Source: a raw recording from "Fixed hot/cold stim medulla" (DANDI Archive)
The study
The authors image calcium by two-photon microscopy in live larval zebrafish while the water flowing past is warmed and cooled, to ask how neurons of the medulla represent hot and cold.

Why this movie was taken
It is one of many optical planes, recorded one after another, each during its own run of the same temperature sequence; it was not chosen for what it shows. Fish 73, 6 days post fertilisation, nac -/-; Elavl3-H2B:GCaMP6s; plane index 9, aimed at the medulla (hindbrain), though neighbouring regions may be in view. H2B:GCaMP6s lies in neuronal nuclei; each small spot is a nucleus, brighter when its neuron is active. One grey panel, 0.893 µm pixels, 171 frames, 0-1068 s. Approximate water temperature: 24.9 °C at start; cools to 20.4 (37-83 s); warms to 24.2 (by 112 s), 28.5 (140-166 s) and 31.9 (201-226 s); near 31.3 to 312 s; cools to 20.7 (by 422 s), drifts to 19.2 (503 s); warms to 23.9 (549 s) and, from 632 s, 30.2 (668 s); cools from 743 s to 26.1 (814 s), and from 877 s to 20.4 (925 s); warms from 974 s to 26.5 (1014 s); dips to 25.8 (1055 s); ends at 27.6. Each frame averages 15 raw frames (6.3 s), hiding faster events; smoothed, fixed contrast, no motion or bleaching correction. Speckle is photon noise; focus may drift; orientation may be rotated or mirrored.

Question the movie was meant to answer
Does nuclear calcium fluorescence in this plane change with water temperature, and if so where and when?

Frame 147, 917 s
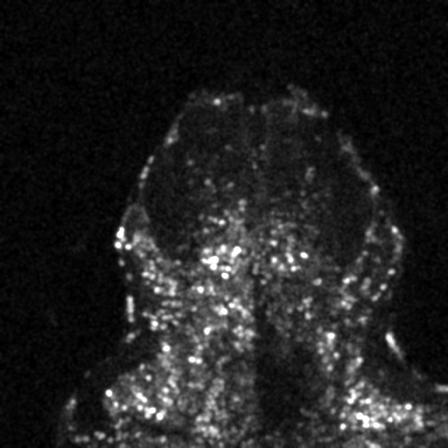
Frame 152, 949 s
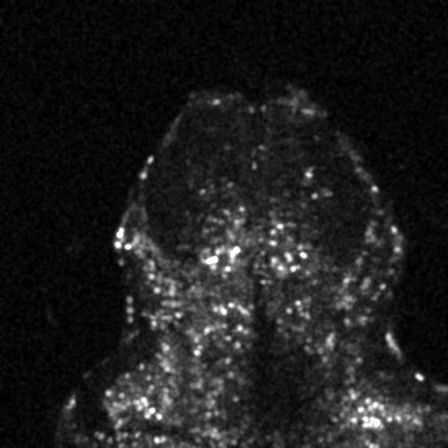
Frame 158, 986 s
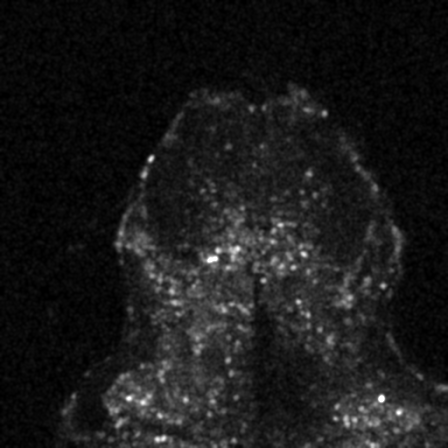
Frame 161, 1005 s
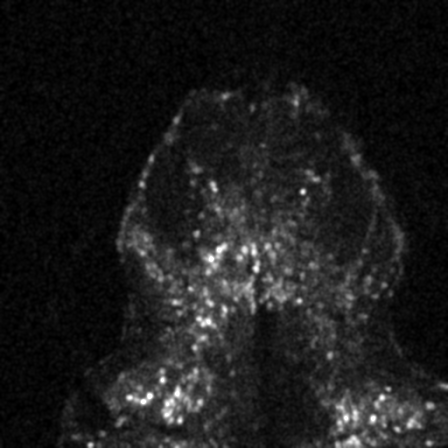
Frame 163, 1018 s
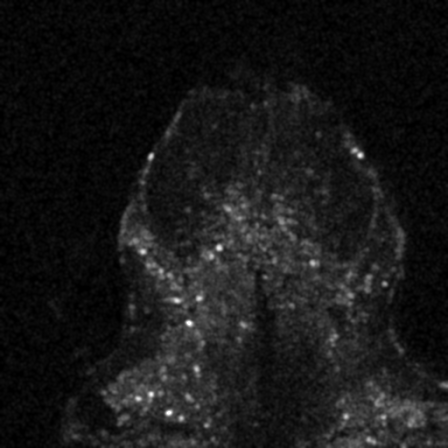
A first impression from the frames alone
Cold-recruited neurons shut off when warming begins, in water colder than the level that recruited them. Most of these cells switched on at about 22-26 °C during cooling. After the cold holds many lose signal within 1-2 frames of rewarming, at only about 20-22 °C (974 to 986 s, and by 521 s). The same loss is seen near 22 °C at 94 s. The system therefore behaves differently in the two directions. Slow calcium clearance alone does not obviously explain cells that held for about 50 s and then fell together. Active inhibition driven by warming, added to loss of cold drive, is a guess worth testing. Movement in depth at rewarming could sharpen the fall.

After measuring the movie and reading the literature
Cold-driven brain cells switch off as warming starts
In this zebrafish larva's hindbrain, most nerve cells that light up as the water cools fade soon after it begins to warm, while it is still colder than the level at which they lit up, so they seem to follow the direction of temperature change as well as the temperature; this held in a second fish only after long cold periods, and in a third not reliably.

What speaks against the finding comes first. Most cells did not hold steady in the cold: the median cell had already sunk to 0.61 of its peak, and only a fifth kept more than 90%. One of three fish disagrees in two of its three cold episodes, and a second in the short first one. No test of mechanism was possible.

What is seen in this movie is still clear. When the water cools, many hindbrain nuclei brighten; when it begins to warm they darken, in water colder than when they brightened. I picked 226 cold-recruited nuclei from the middle episode and tested the last. Compared at equal temperature, 193 of 226 were brighter on cooling than on rewarming; nuclei indifferent to cold showed almost no difference. Of 194 still active in the cold, 138 had lost more than half their signal by frame 158, the second warming frame. In 119 of 194 that fall beat every two-frame fall tested in the hold, against 38 for a mock onset. My first estimate, 90% of cells switching off colder than they switched on, used a rule that noise favours; a stricter rule gives 121 of 181.

Three other planes of the same fish repeat it, as does fish 91 after long cooling (272 of 300 cells). Fish 92 does not in that episode (35 of 155); it warmed fast and the image moved, but that does not turn it into support.

Depth change is an unlikely cause of the first two frames, since unresponsive nuclei kept most of their pattern, but it intrudes from frame 159. Each frame averages 6.3 s. A one-frame misalignment halves the effect without reversing it in fish 73; a larger sensor lag was excluded only for a simple static code, by a population model.

A cell that merely reads cold over-predicts signal at rewarming. Models that compare present temperature with roughly the last minute, or follow signed rate, predict unseen episodes better in fish 73, and less well in fish 91. Level plus adaptation still leaves the fall slightly too slow. Adding warming suppression to it improves none of five recordings, yet a signed-rate model with suppression fits fish 73 as well. The reader's active inhibition is therefore neither required nor excluded. The indicator clears fast enough for simple loss of drive.

The nearest opened paper describes transient and sustained cool neurons in mouse cortex; cold receptors excited by cooling and inhibited by warming are known in insects. No source paper was found. What remains new is a description: direction-dependent cold responses in larval zebrafish hindbrain, clear in one fish, partial in a second.

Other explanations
1. Active inhibition driven by warming (the reader's guess). For: a signed-rate model with warming suppression has lower rewarming error than level plus adaptation in all four fish 73 recordings (0.14-0.21 against 0.23-0.28), and the adaptation model leaves the fall too slow. Against: lower-error result reverses in fish 91 (0.30 against 0.24); adding suppression to the adaptation model improves held-out R2 in 0 of 5 recordings, fitted size 0-0.66, though simulated suppression of 1.0 is recovered as 1.0-1.4. Needs blockers or afferent recording; not possible here. About 0.2.
2. Thermometer lag or frame timing. For: it acts in the right direction, and a one-frame shift cuts the median episode 3 difference from 0.93 to 0.42 in the main movie and from 1.16 to 0.17 in fish 91, so a lag of two or more frames, which I did not test cell by cell, might remove that episode's effect. Against: a static code with a lead up to 40 s runs to its limit and badly under-predicts the hold, and the fall starts in the first warming frame. About 0.12 as main cause.
3. Depth or lateral movement. Against: four depths of fish 73 agree; non-cold nuclei are fairly stable at frames 157-158. For: drift follows temperature and the pattern changes from frame 159; depth correction was not possible. About 0.05.
4. Slow indicator decay continuing from the hold. Against: 5-12 fold faster at rewarming in the main movie. For: only 1.2 fold in fish 92 episode 3, and 75 of 194 main-movie cells do not beat their fastest hold interval. About 0.04.
5. Temperature effect on the indicator. Against: non-cold nuclei change about 10%. Below 0.03.

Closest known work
Nearest opened: PMC9946826 (passages), mouse cortex: transient and sustained cool neurons; transient ones follow change and are not activated by slow onsets. Same: mixed change and level coding of cooling. Differs: cortex, 2 s and 10 s stimuli, no slow rewarming limb in the passages read.
PMC4843090 (opened in passages): insect cold receptors are excited by cooling and inhibited by warming. Same sign logic, in the periphery.
PMC4851551 (opened in passages): Drosophila larval cool cells raise calcium on cooling and lower it on warming during a 14-20 °C sinusoid. Sensory neurons, another phylum.
PMC12151342 (opened): larval zebrafish swim initiation depends on absolute temperature and its change at 25-28 °C. No cold medulla recording.
What is left as new: the direction dependence of cold-recruited nuclei in larval zebrafish hindbrain during slow cooling, holding and rewarming, as a description only.
Recalled, not opened: vertebrate cold fibres (burst on cooling, pause on warming), spinal cooling neurons reporting relative change, cross-inhibiting thermosensors in fly larvae.

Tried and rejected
Static cold code, static code with a lead up to 40 s, and static plus cooling rate without warming loss. First-crossing half-levels as the main measure: noise biases them toward the finding, so matched-temperature counts and last crossings replace them. Scripts in checks failed and were rerun; a check output was cut off for fish 92. Fish 92 was left out of cross-validation because of movement, which removes a disagreeing case from the fits but not from the counts. Searches 11, 14, 15, 22 and 24 found no vertebrate report of cold neurons shutting off at rewarming.
Not run: depth correction, cell-by-cell models, timing shifts beyond one frame per cell, inhibitory blockers, small warming steps in deep cold.
Could processing make it? Averaging 15 raw frames can blur onset by about one frame; one-frame shifts leave the direction unchanged in fish 73 (130 of 171 to 194 of 209 cells) but shrink it in the unfavourable direction. Smoothing and fixed contrast act alike on both limbs.

